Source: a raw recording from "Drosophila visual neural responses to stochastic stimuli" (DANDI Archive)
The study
The authors alter ion channel expression in single cell types of the Drosophila motion-detection circuit and ask how the timing of excitatory and inhibitory inputs relates to the speed tuning of motion detection. Direction-selective T4 cells respond to light edges and receive excitation from Mi1 and Tm3 and inhibition from Mi4 and CT1.

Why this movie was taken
It is from a control fly (female, no manipulation listed, Mi1_GC6f), in a collection that also holds flies with manipulated Mi1. Mi1 neurons, medulla inputs to T4, express GCaMP6f (brighter when calcium rises) and are imaged by two-photon microscopy (930 nm) in the optic lobe of a living fly. One fluorescence panel. The session used visual stimuli, but what was shown during this clip, and when, is not stored. The excerpt is raw frames 8533-9312 of 10105, 4 averaged per frame: 195 frames, 0 to 59.69 s at the stated 13 Hz (the series header says 3 Hz, taken as an error). 1 px smoothing, fixed contrast, gamma 0.9, enlarged 2x; scale not recorded. Frames appear already motion-corrected, so jumps or black margins may be artefacts; horizontal stripes or uniform flicker are probably stray stimulus light. Bleaching is uncorrected; the view may be rotated or mirrored. No structures are labelled.

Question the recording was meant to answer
How does calcium in control Mi1 neurons change over time during a visual stimulation session, and where in the field?

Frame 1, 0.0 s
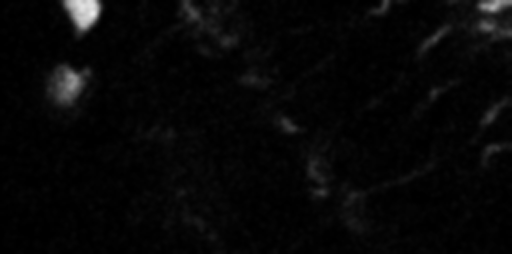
Mi1 neurons are repeating columnar cells of the fly medulla, roughly one per point in visual space. From other work, photoreceptors drive L1, whose glutamate inhibits Mi1. When light rises, L1 releases less, Mi1 is freed from inhibition and depolarizes, and calcium enters through voltage-gated channels. Mi1 then releases acetylcholine onto T4 dendrites in the deep medulla, where its timing relative to Tm3, Mi4 and CT1 helps set T4's preferred speed. This control fly shows how unmanipulated Mi1 calcium behaves. GCaMP6f smooths the underlying voltage, so brief changes will look slower and smaller.

At this moment most of the labelled arbor is dim. A diagonal row of faint patches is probably a layer of Mi1 arbors or terminals, one or a few columns per patch, and the thin, roughly parallel strokes on one side are probably neurites running between layers. The two large rounded profiles at the opposite edge look like cell bodies, though whether they belong to Mi1 is uncertain. Their strong signal need not mean activity, because a soma holds much indicator. Likewise, one frame cannot separate resting calcium from weak expression or a shallow cut through the arbors, so this serves as a baseline.

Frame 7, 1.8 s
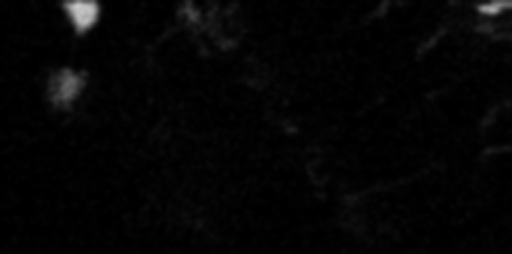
Mi1 calcium probably falls across nearly all of the labelled arbor, after a small shared rise in the first 0.3 to 0.6 s. The middle and deeper patches of the diagonal row hold until about 0.6 s, fade from roughly 0.9 s and keep only about a quarter to a third of their peak by 1.8 s, and most far-side neurites dim with them. Decay over about a second suits calcium being pumped out and unbinding from GCaMP6f once entry stops. Darkening could cause this by making L1 release more glutamate and inhibit Mi1 again, but the stimulus is unknown.

The fall is shared but unequal: the patches at the row's upper end lose only about a third of their peak and so end near their starting level, the bright profile near the corner holds until 1.5 s, and both somata lose about a quarter to a third. Columns viewing different points could differ this way, and larger compartments could clear calcium more slowly, but a small focus shift could contribute too, since some neurite outlines also change. The first frame was therefore not a resting baseline, as the arbor's signal can drop well below it.

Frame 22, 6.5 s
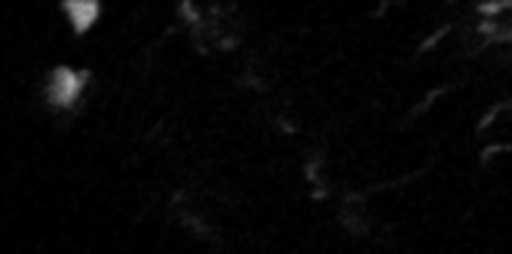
Mi1 calcium probably recovers in repeated, local rises, so the earlier fade looks like one phase of ongoing fluctuation. After a low at 2.5 s, the lower patches of the diagonal row brighten by 3.4 s but are weak again at 4.9 s, just when the upper patches and far-side neurites strengthen. Most of the arbor dims at 5.5 s, then many patches and neurites return together at 6.5 s, with a faint group appearing below the somata. Columns viewing different points could be disinhibited at different moments as local light changes, though the stimulus is unknown.

The lower soma behaves differently: it brightens from 2.5 to 5.5 s and stays bright while the arbor dips. Calcium may clear more slowly from its larger volume, or it may serve a different column. The steadier upper soma argues against a uniform brightness change, but the lower soma's sharper inner side and small projection leave a focus shift possible.

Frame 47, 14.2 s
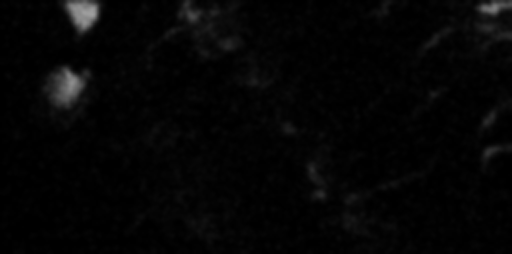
Mi1 calcium rises twice across most of the arbor and then sinks, with no lasting shift. The first rise is fast and broad: between 7.1 and 7.7 s the middle patch of the diagonal row roughly triples and the lower bent far-edge neurite more than doubles, and far-side neurites stay high to about 8.3 s. After a dip near 9 s, a second rise at 10.5 to 11.1 s is strongest in the lower patches, while the middle patch regains only about half its first peak. The row is then low from about 12.3 to 12.9 s, and a brief partial recovery at 13.8 s is already fading at 14.2 s. Release from L1 inhibition followed by calcium clearance could produce this, though the stimulus is unknown. Columns viewing different points may explain why the two rises favour different patches.

The upper soma now takes part: it climbs from about 7 to 8.3 s and sinks back by 12.6 s, more smoothly than the row. The lower soma also roughly follows the arbor, dipping near 9.5 and 12.6 s and peaking at 10.8 s. This weakens the earlier idea that it behaves separately, although it stays bright at 11.7 s as the row fades. Slower somatic clearance or shared tissue movement remains possible.

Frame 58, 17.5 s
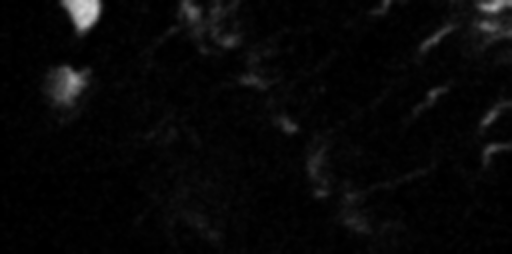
Mi1 calcium probably falls, then climbs across the arbor to a higher level than at 14.2 s. The row is low from 14.8 to 16.6 s and the far-side neurites from 14.8 to 15.1 s; a one-frame rise at 15.7 s, clearest in the long shaft, mid-field neurite and lower soma, is gone by 16.0 s. The upper bent far-edge neurite recovers first, at 16.3 s; the middle patch follows abruptly at 16.9 s, and the upper patches and remaining neurites are strongest at 17.5 s. A climb spread over about a second is slow for GCaMP6f's rise, so it probably reflects sustained or repeated relief from L1 inhibition. The stagger could mean that columns met a light change at different moments, but the stimulus is unknown.

Most far-side neurites keep their outlines from 16.0 s while brightening, which favours calcium over a focus shift there. The mid-field neurite, however, already lengthens at 15.4 s, so some movement remains possible around the brief 15.7 s rise. The upper soma brightens with the arbor, but the lower one does not exceed its 14.2 s level, so its link to the arbor is looser than the last note suggested.

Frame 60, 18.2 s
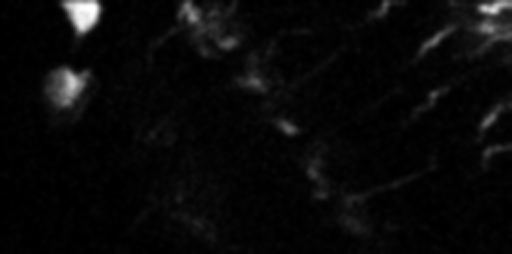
Mi1 calcium keeps climbing through this interval, in the arbor and the somata together. From 17.5 to 17.8 s the middle patch of the diagonal row and the patch above it gain about two thirds, and the upper cluster follows at 18.2 s; the far-side neurites gain more modestly, and the lower bent far-edge neurite fluctuates without a net gain. Columns that have been freed from L1 inhibition probably let in calcium faster than they clear it, though the stimulus is unknown.

Both somata brighten stepwise over the same two steps, and the lower soma is brightest at 18.2 s. The two middle patches level off by 17.8 s, so any somatic lag here is no more than about 0.3 s and one rise cannot establish it. Calcium entering mainly in the arbor and building up later in the larger soma would fit such a lag.

Thin processes between the diagonal row and the far-side neurites also become traceable, and the long one beside the lower patches stays clear. These may be axon shafts whose calcium rises as their columns stay disinhibited. However, the lower patches change outline while the lower soma fills out on its outer side, so a slight focus shift may contribute to the soma and shaft changes.

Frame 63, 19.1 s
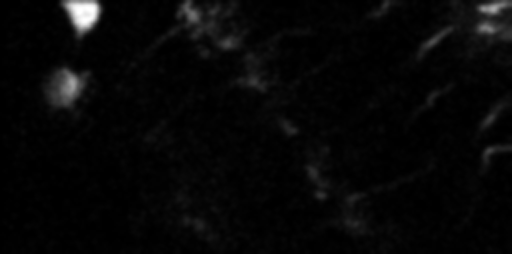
Mi1 calcium stays high to 18.8 s and then appears to drop almost everywhere in a single step. The upper cluster and corner processes are strongest at 18.5 s, and the lower bent far-edge neurite at 18.8 s. By 19.1 s the middle patch of the diagonal row, the mid-field neurite, the long shaft and both bent neurites have each lost about a third or more, within 0.3 s. The broad fall at the start of the movie took over a second, so clearance after returning L1 inhibition is a poor match for a drop this fast and simultaneous. A brief tissue movement may account for part of it, and one frame cannot show that the high phase has ended.

The upper soma barely changes, losing about 3 percent. The lower soma drops by 18.5 s, when the lower patches are briefly stronger, and is dimmer at 19.1 s. That order weakens the earlier idea that it lags the arbor; it may serve another column or have shifted in focus.

A thin process running from the upper cluster toward the somata becomes straighter at 19.1 s, which also points to movement. It cannot be traced to either soma, so it may be an axon shaft between arbor layers or a cell-body fibre.

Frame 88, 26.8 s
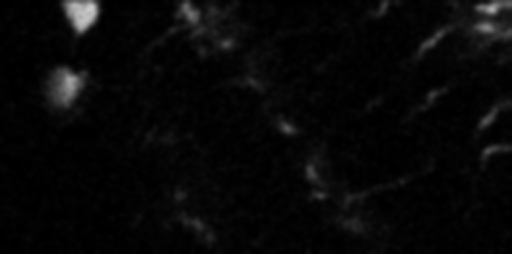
Mi1 calcium rebounds at once, declines over several seconds, and rises sharply at the end. By 19.4 s the middle patch of the diagonal row and the mid-field neurite have doubled again, so the 19.1 s drop was a flicker. A real decline follows: the row, the group below the somata and the far-side neurites rise briefly at 20.3 s, then sink to a low near 22.8 to 23.1 s and stay mostly low until 26.2 s. Returning L1 inhibition would leave clearance to dominate, though the stimulus is unknown. A brief rise at 24.9 s mainly involves the lowest patches, the long shaft, the corner and the lower soma.

Between 26.2 and 26.8 s the middle patch roughly triples and the group below the somata and the far-side neurites gain strongly. Similar broad rises began about ten and twenty seconds earlier, so this may be one repeating response, perhaps to a cyclic stimulus.

The upper soma declines smoothly from about 19 to 25 s, more slowly than the middle patch, as slow somatic clearance would predict. The lower soma is already bright at 25.2 s, before the arbor's rise, so it does not simply lag. The thin process from the upper cluster changes its course, so small focus shifts may contribute to thin structures.

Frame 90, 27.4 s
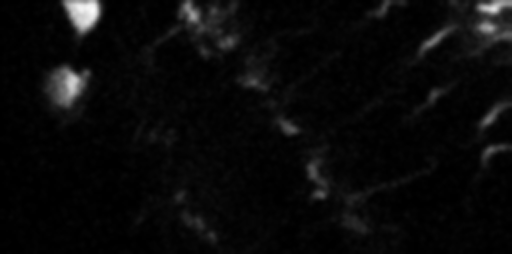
Mi1 calcium climbs steeply through most of the arbor, so 26.8 s was early in the rise. The patch above the middle one, which had lagged, nearly doubles by 27.1 s and holds. The upper cluster gains about 40 percent by 27.4 s, and the lower patches follow most clearly by then. Several far-side neurites, both bent far-edge ones included, strengthen by roughly a fifth to a half. Columns being freed from L1 inhibition at slightly different moments could produce the stagger, though the stimulus is unknown. So broad a rise suggests a drive shared by many columns.

Both somata brighten in step with the arbor at 27.1 s and gain a little more by 27.4 s. No lag can be read from either, and the somata may belong to different columns.

The rise is not equal everywhere: the group below the somata gains only about a tenth, and the long shaft beside the lower patches strengthens at 27.1 s and changes little overall. Faint shafts also appear between the row and the far-side neurites, as a general rise in calcium would predict, although slight movement could make some of them visible.

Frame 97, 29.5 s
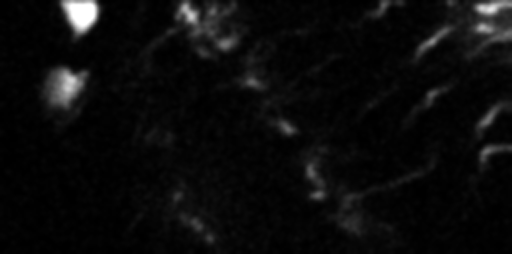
Mi1 calcium keeps climbing, but more slowly than in the initial rise. The upper cluster and the group below the somata gain about a third to two fifths over these two seconds, the mid-field neurite about a quarter, and the middle patch of the diagonal row a little, after a slight dip around 27.7 to 28.0 s. Calcium entry must therefore continue and exceed clearance. Sustained relief from L1 inhibition could do this, as could light changes too rapid for GCaMP6f to separate, but the stimulus is unknown. In other work, Mi1 terminals answer a light step with a calcium transient and then a lower sustained plateau (PMC13211874); a climb this long is not that simple form.

The upper soma strengthens to near the top of the display range, so its later gains are hidden, while the lower one changes little, so neither shows a separate event. The long shaft beside the lower patches is clearly stronger by 29.5 s. Faint shafts between the row and the far-side neurites come and go while the patches hold, which suggests small tissue movements more than calcium changes.

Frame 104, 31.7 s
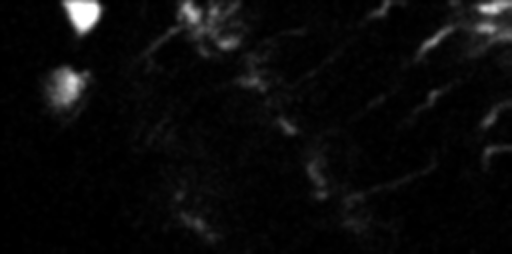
Mi1 calcium climbs to a broad peak at about 31.1 s and then falls sharply. At the peak most of the row, far-side neurites and lower soma are the brightest they have been so far, so the high phase that began near 26.5 s lasted almost five seconds. By 31.7 s the middle and lower patches of the diagonal row, the long shaft, the mid-field neurite and both bent far-edge neurites have lost about 35 to 40 percent. Calcium entry probably dropped in many columns at once as L1 inhibition returned, leaving clearance to dominate, but the stimulus is unknown.

The fall is graded: the upper cluster, the corner processes and the neurite below them lose only about 10 to 20 percent, as does the lower soma. Bulkier compartments may clear calcium more slowly, or their columns may see different light. The upper soma is at the top of the display range, so no change can be read from it.

The thin process from the upper cluster becomes easier to trace and shows a short side branch from 31.1 s, which tissue movement could reveal without any change in calcium.

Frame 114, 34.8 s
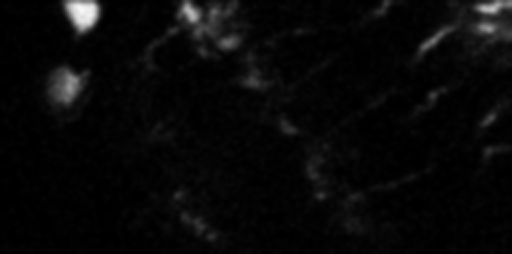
Mi1 calcium settles at an intermediate level in the row and far-edge neurites, with brief rises, and drops at the end. The sharp fall at 31.7 s did not run on: the middle and lower patches of the diagonal row stay near half to two thirds of their earlier peak, and many regions rise together for a frame or two at 32.3, 33.5 and 34.5 s. By 34.8 s the middle, lower and lowest patches and both bent far-edge neurites have lost about a third to a half within 0.3 s. Calcium entry probably continued at a reduced rate and nearly balanced clearance, perhaps under partial L1 inhibition, though the stimulus is unknown. The short rises could be responses to brief light changes, but their single-frame edges are also what small movements would give. The upper cluster loses only about 7 percent in the last step.

The lower soma falls by about a third, irregularly, and is already lower from 32.9 s, before the row's final loss; it keeps its outline and projection, which favours falling calcium. The upper soma also declines, from near the top of the display range. The forked process from the upper cluster alternates between a straight and a bent course, so tissue movement best explains its side branch.

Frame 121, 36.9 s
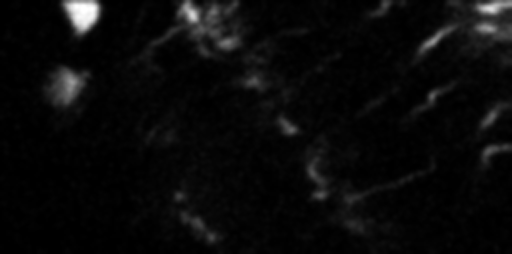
Mi1 calcium recovers across much of the arbor, so the loss at 34.8 s was brief. The middle and lower patches of the diagonal row rebound at 35.1 s, sag again, then firm up at 36.6 to 36.9 s, when the middle patch is about twice its 34.8 s level. The lower bent far-edge neurite stays low until 36.0 s and more than doubles by 36.9 s; the upper one nearly doubles over the interval. Calcium entry has probably overtaken clearance again as L1 inhibition eased, though the stimulus is unknown. This new rise comes about ten seconds after the one near 26.5 s, which fits a repeating drive.

The recovery is broad but unequal: the upper cluster, the corner processes and the neurite below them dip slightly at first and end about a tenth to a quarter above their 34.8 s levels, and the upper soma also ends a little brighter. The lower soma alone stays at its reduced level, as might happen if it serves another column or responds slowly. The forked process from the upper cluster straightens again, while faint shafts near the row come and go, so small focus shifts may add to the apparent gain in thin processes.

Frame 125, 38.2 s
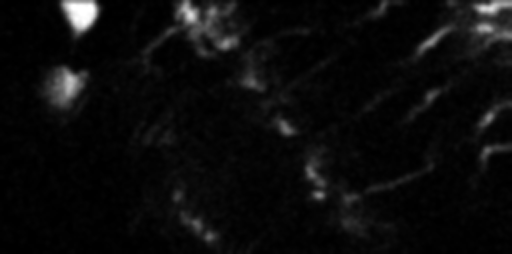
Mi1 calcium climbs to a new high after a one-frame dip, and the lower soma now joins the rise. At 37.2 s the middle and lower patches of the diagonal row, both bent far-edge neurites and the lower soma weaken. By 37.5 s the arbor is back or brighter, with the lowest patches and the long shaft up by more than half. The middle and lower patches then exceed their 36.9 s level and are close to their strongest at 38.2 s. Renewed calcium entry as L1 inhibition eases could explain the climb, though the stimulus is unknown. The dip lasts about 0.3 s, faster than the broad falls of a second or more, and the upper cluster and long shaft barely take part. The forked process bends at the same moment, so tissue movement may account for some of it.

The lower soma climbs from 37.5 to 38.2 s and ends clearly brighter than at 36.9 s, so its reduced level was not lasting. It may be a slow somatic response to the arbor's recovery. However, its gain is strongest on the inner side, and faint parallel processes between it and the row appear at the same time, so a focus shift could contribute.

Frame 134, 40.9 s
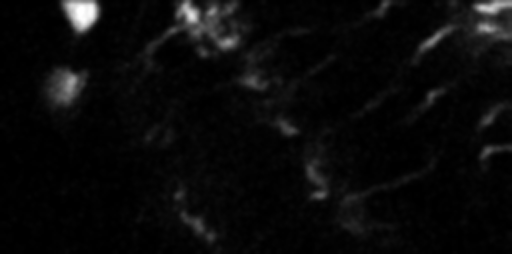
Mi1 calcium holds for about two seconds at the highest level reached so far in the row, then falls. The middle and lower patches of the diagonal row, the upper cluster and the long shaft stay near their maxima, with flicker, until 40.3 s. Between 40.3 and 40.9 s the middle and lower patches and the upper bent far-edge neurite lose about a quarter to a third and the long shaft almost half. Calcium entry probably matched clearance during the plateau and then slowed as L1 inhibition partly returned, though the stimulus is unknown. The upper cluster and the neurite near the corner lose less than a tenth, so the fall is unequal.

The lower soma behaves differently. It peaks at 38.5 s, drops to about three quarters of that by 39.1 s, partly rebounds, and sinks further by 40.9 s, so much of its loss comes while the row is still high. That argues against simple slow somatic clearance and fits a soma serving another column. Its bright inner side fades most, and the faint parallel processes near it thin out too. Since both also appeared together, a small focus shift may contribute to the gain and the loss.

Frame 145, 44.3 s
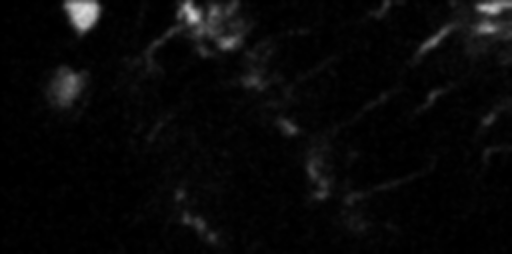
Mi1 calcium declines slowly, with different processes leaving the high level at different times. The lower bent far-edge neurite goes first, losing most of its signal between 41.8 and 42.5 s; it partly returns at 43.7 s and is faint again at 44.3 s. The upper bent one follows, sinking steadily from 42.2 s to about half by 43.4 s. The middle patch of the diagonal row brightens briefly at 42.2 to 42.5 s, then loses roughly a third by 44.3 s, while the lower patches fluctuate without a clear loss. The long shaft weakens from 42.5 s, and the upper cluster declines by only about a sixth. Calcium entry probably falls behind clearance in some columns before others, perhaps as L1 inhibition returns or their local light differs, though the stimulus is unknown. In the last 0.3 s most regions weaken together, which a small movement could exaggerate.

The lower soma stays bright until about 42.5 s, then dims stepwise by about a third, and the upper soma loses about a fifth over the interval. By 44.3 s the lower soma has become narrower and nearly lost its inner projection, so a slight focus shift may contribute there.

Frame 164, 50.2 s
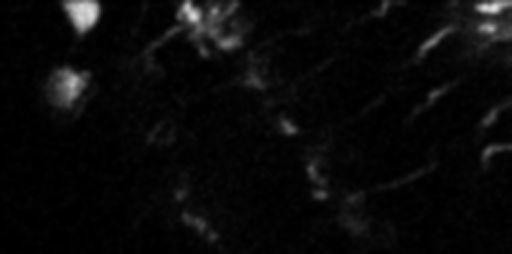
Mi1 calcium reaches a low in the diagonal row and then recovers in a new but weaker rise. The middle and lower patches sink to about 40 percent of their maxima by 46.2 s and almost double by 46.8 s, along with the long shaft and the far-edge neurites. This comes about ten seconds after the rise near 36.6 s, as a repeating drive would give. Renewed calcium entry as L1 inhibition eases could produce it, though the stimulus is unknown. The level then fluctuates, with shared dips at 47.7 and 49.5 s, and rises again at 50.2 s.

The bent far-edge neurites take part and start slightly early: the lower one is already recovering at 46.2 s, while the row is at its low, and both are clearly brighter at 50.2 s than at 44.3 s. Their columns may have seen different light. The upper cluster changes little throughout.

The lower soma also brightens a little at 46.2 s against the row, slips back, and is brightest at 50.2 s, so it again does not simply lag the patches. Its inner projection returns before that gain, so a small focus shift may contribute to the soma's rise.

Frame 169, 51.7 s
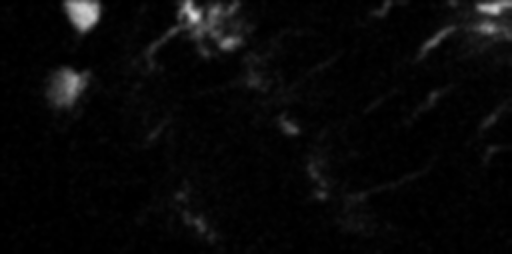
Mi1 calcium probably falls across much of the arbor, most strongly in the far-edge processes, so the gain at 50.2 s was short-lived. The lower bent neurite weakens by 50.5 s and has lost about 70 percent by 51.7 s; the upper one also drops by 50.5 s, rebounds at 51.4 s and dims again. The lower patches of the diagonal row, the long shaft and the mid-field neurite lose more than a third over the same time, while the middle patch dips around 50.8 to 51.1 s, recovers, and ends about a fifth lower. A loss spread over about 1.5 s suits calcium entry falling behind clearance as L1 inhibition partly returns, though the stimulus is unknown. The upper cluster loses only about 5 percent, as it might if its columns saw different light.

The lower soma is brightest one frame later, at 50.5 s, and then dims modestly with a brief rebound at 51.4 s; one frame is too little to establish a lag. The upper bent neurite changes outline at its rebound and the forked process bends again, so small tissue movements may cause some of the faster steps.

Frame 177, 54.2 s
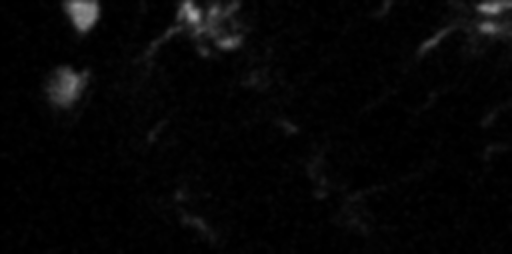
Mi1 calcium probably falls further across most of the labelled arbor, so the decline under way at 51.7 s becomes a broad low. The lower patches of the diagonal row still hold at 52.0 s, but they and the middle patch are weak by 52.6 s and faint by 53.2 s, with only a slight rebound at 53.5 s. The mid-field neurite and the upper bent far-edge neurite fade over the same period, the lower bent one is already near its floor, and the group below the somata follows more slowly. Clearance after calcium entry slows, perhaps as L1 inhibition returns, would suit this pace, though the stimulus is unknown. The upper cluster also loses about a quarter, unlike in several earlier falls.

The lower soma stays bright until about 53.5 s, then dims to 54.2 s while keeping its outline and inner projection. Here it does trail the row, as slow somatic clearance predicts, but earlier intervals did not show this consistently. The upper soma instead declines gradually alongside the arbor. The forked process again alternates between bent and straight, so slight movement may exaggerate the loss in thin processes.

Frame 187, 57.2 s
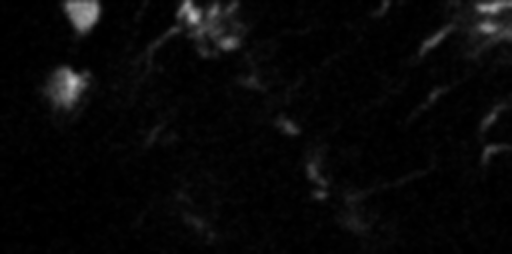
Mi1 calcium probably stays low for about two seconds, then recovers across much of the arbor, so the broad fall at 54.2 s was another trough. The diagonal row only flickers until 56.3 s, when its middle patch is nearly lost while the bent far-edge neurites are already strengthening. The lower patches follow by 56.6 s and the middle patch by 57.2 s, when most far-side neurites are also clear. Calcium entry probably overtakes clearance as L1 inhibition eases, in some columns before others, though the stimulus is unknown. The rise again comes about ten seconds after the previous broad one near 46.5 s, which strengthens the case for a repeating drive. Most of the row stays far below its level around 38 to 40 s, so the size of the response varies between repeats. The group below the somata recovers only weakly.

The lower soma brightens at 55.1 to 55.7 s, while the row is still dim, dips at 56.3 s and is brightest at 57.2 s. This early gain again argues against a simple somatic lag. It is strongest on the inner side, and the forked process changes course meanwhile, so a small focus shift may contribute. The upper soma instead turns up only with the arbor, from about 56.6 s.

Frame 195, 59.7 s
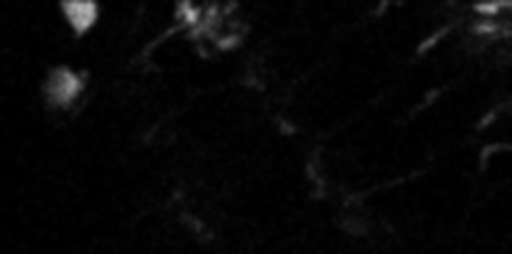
Mi1 calcium probably slips back after the 57.2 s recovery, mainly in the diagonal row. The lower patches weaken by 58.2 s and stay dim, while the middle patch holds until about 58.8 s and is weaker from 59.1 s. Calcium entry probably falls slightly behind clearance again, perhaps under partial L1 inhibition, though the stimulus is unknown. The lower bent far-edge neurite drops by 58.2 s and partly returns at 59.7 s, while the upper cluster largely holds and the long shaft stays traceable, so the loss is again local.

The lower soma peaks at 57.5 s, then loses its bright inner side and stays lower, roughly with the lower patches. It keeps its outline and projection, which favours falling calcium, but a thin process below it fades within 0.3 s at the end, so movement still contributes. The upper soma goes on rising a little, to about 58.8 s, after the row has begun to fade.

Over the minute, this control fly's Mi1 calcium rises and falls about every ten seconds in much of the arbor. The cycles grow to a maximum around 27 to 41 s and shrink again, but the upper cluster ends about three times as bright as it began. Without stimulus times, evoked and spontaneous changes cannot be separated with certainty.

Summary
Mi1 neurons are columnar medulla cells that relay light increments to T4. From other work, L1 inhibits them; when light rises, that inhibition eases, they depolarize and calcium enters, which GCaMP6f reports with some smoothing. In this control fly, Mi1 calcium rose and fell about every ten seconds across most of the arbor. After an early fall, broad rises began near 7.4, 16.6, 26.5, 36.6, 46.5 and 56.3 s, with fluctuating high phases of about four to five seconds and lower levels between. Responses grew until the third and fourth cycles, around 27 to 31 and 37 to 41 s, and then shrank, with a deep low at 53 to 56 s. Entry alternating with clearance fits these changes. Small tissue movements may exaggerate some one-frame flickers, such as at 19.1 and 37.2 s.

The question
The movie answers this fairly well for time and place, not for cause. The ten-second cycle stands out from slow random drift in the diagonal row, far-side neurites, upper cluster and upper soma, but not clearly in the lower soma. Another control fly shows a similar cycle with nearly the same timing within its session, although two further control clips show it weakly or not at all. A repeating stimulus is therefore the likely driver, but stimulus times are not stored. Regions share the cycle yet differ in detail: row patches and far-edge neurites swing most and fall fastest, whereas the upper cluster and upper soma change more smoothly. The upper cluster also gains overall, ending about three times as bright as at the start, while most of the row ends near its starting level. In-plane movement does not follow the fluctuations, but small focus shifts cannot be excluded.

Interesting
1. The upper cluster's level steps up during the shared rises, then sinks only partly, keeping its outline. The forked process beside it, an axon shaft or cell-body fibre, brightens too. Calcium could be building up over successive responses in these columns; slow focus drift is an alternative. Confidence in calcium is moderate to low. Volumetric imaging with a calcium-insensitive red marker would separate them.

2. The two somata differ. The upper one follows the arbor a few tenths of a second late and declines slowly, as slow somatic clearance predicts; the lower one sometimes leads (55.1 to 55.7 s) and sometimes trails (53.2 to 54.2 s). It may belong to columns with other input. Confidence is moderate for the difference, low for the cause. Tracing single labelled cells while imaging soma and terminals would test it.

3. Responses changed severalfold between cycles. Either the stimulus changed, or gain in the circuit did; in other work, GABAergic C2 feedback limits Mi1's calcium response and speeds its timing (PMC13211874). Confidence is moderate for the change in size, low for the reason. Repeating one identical light step, with and without C2 silenced, alongside a dark control, would separate them.

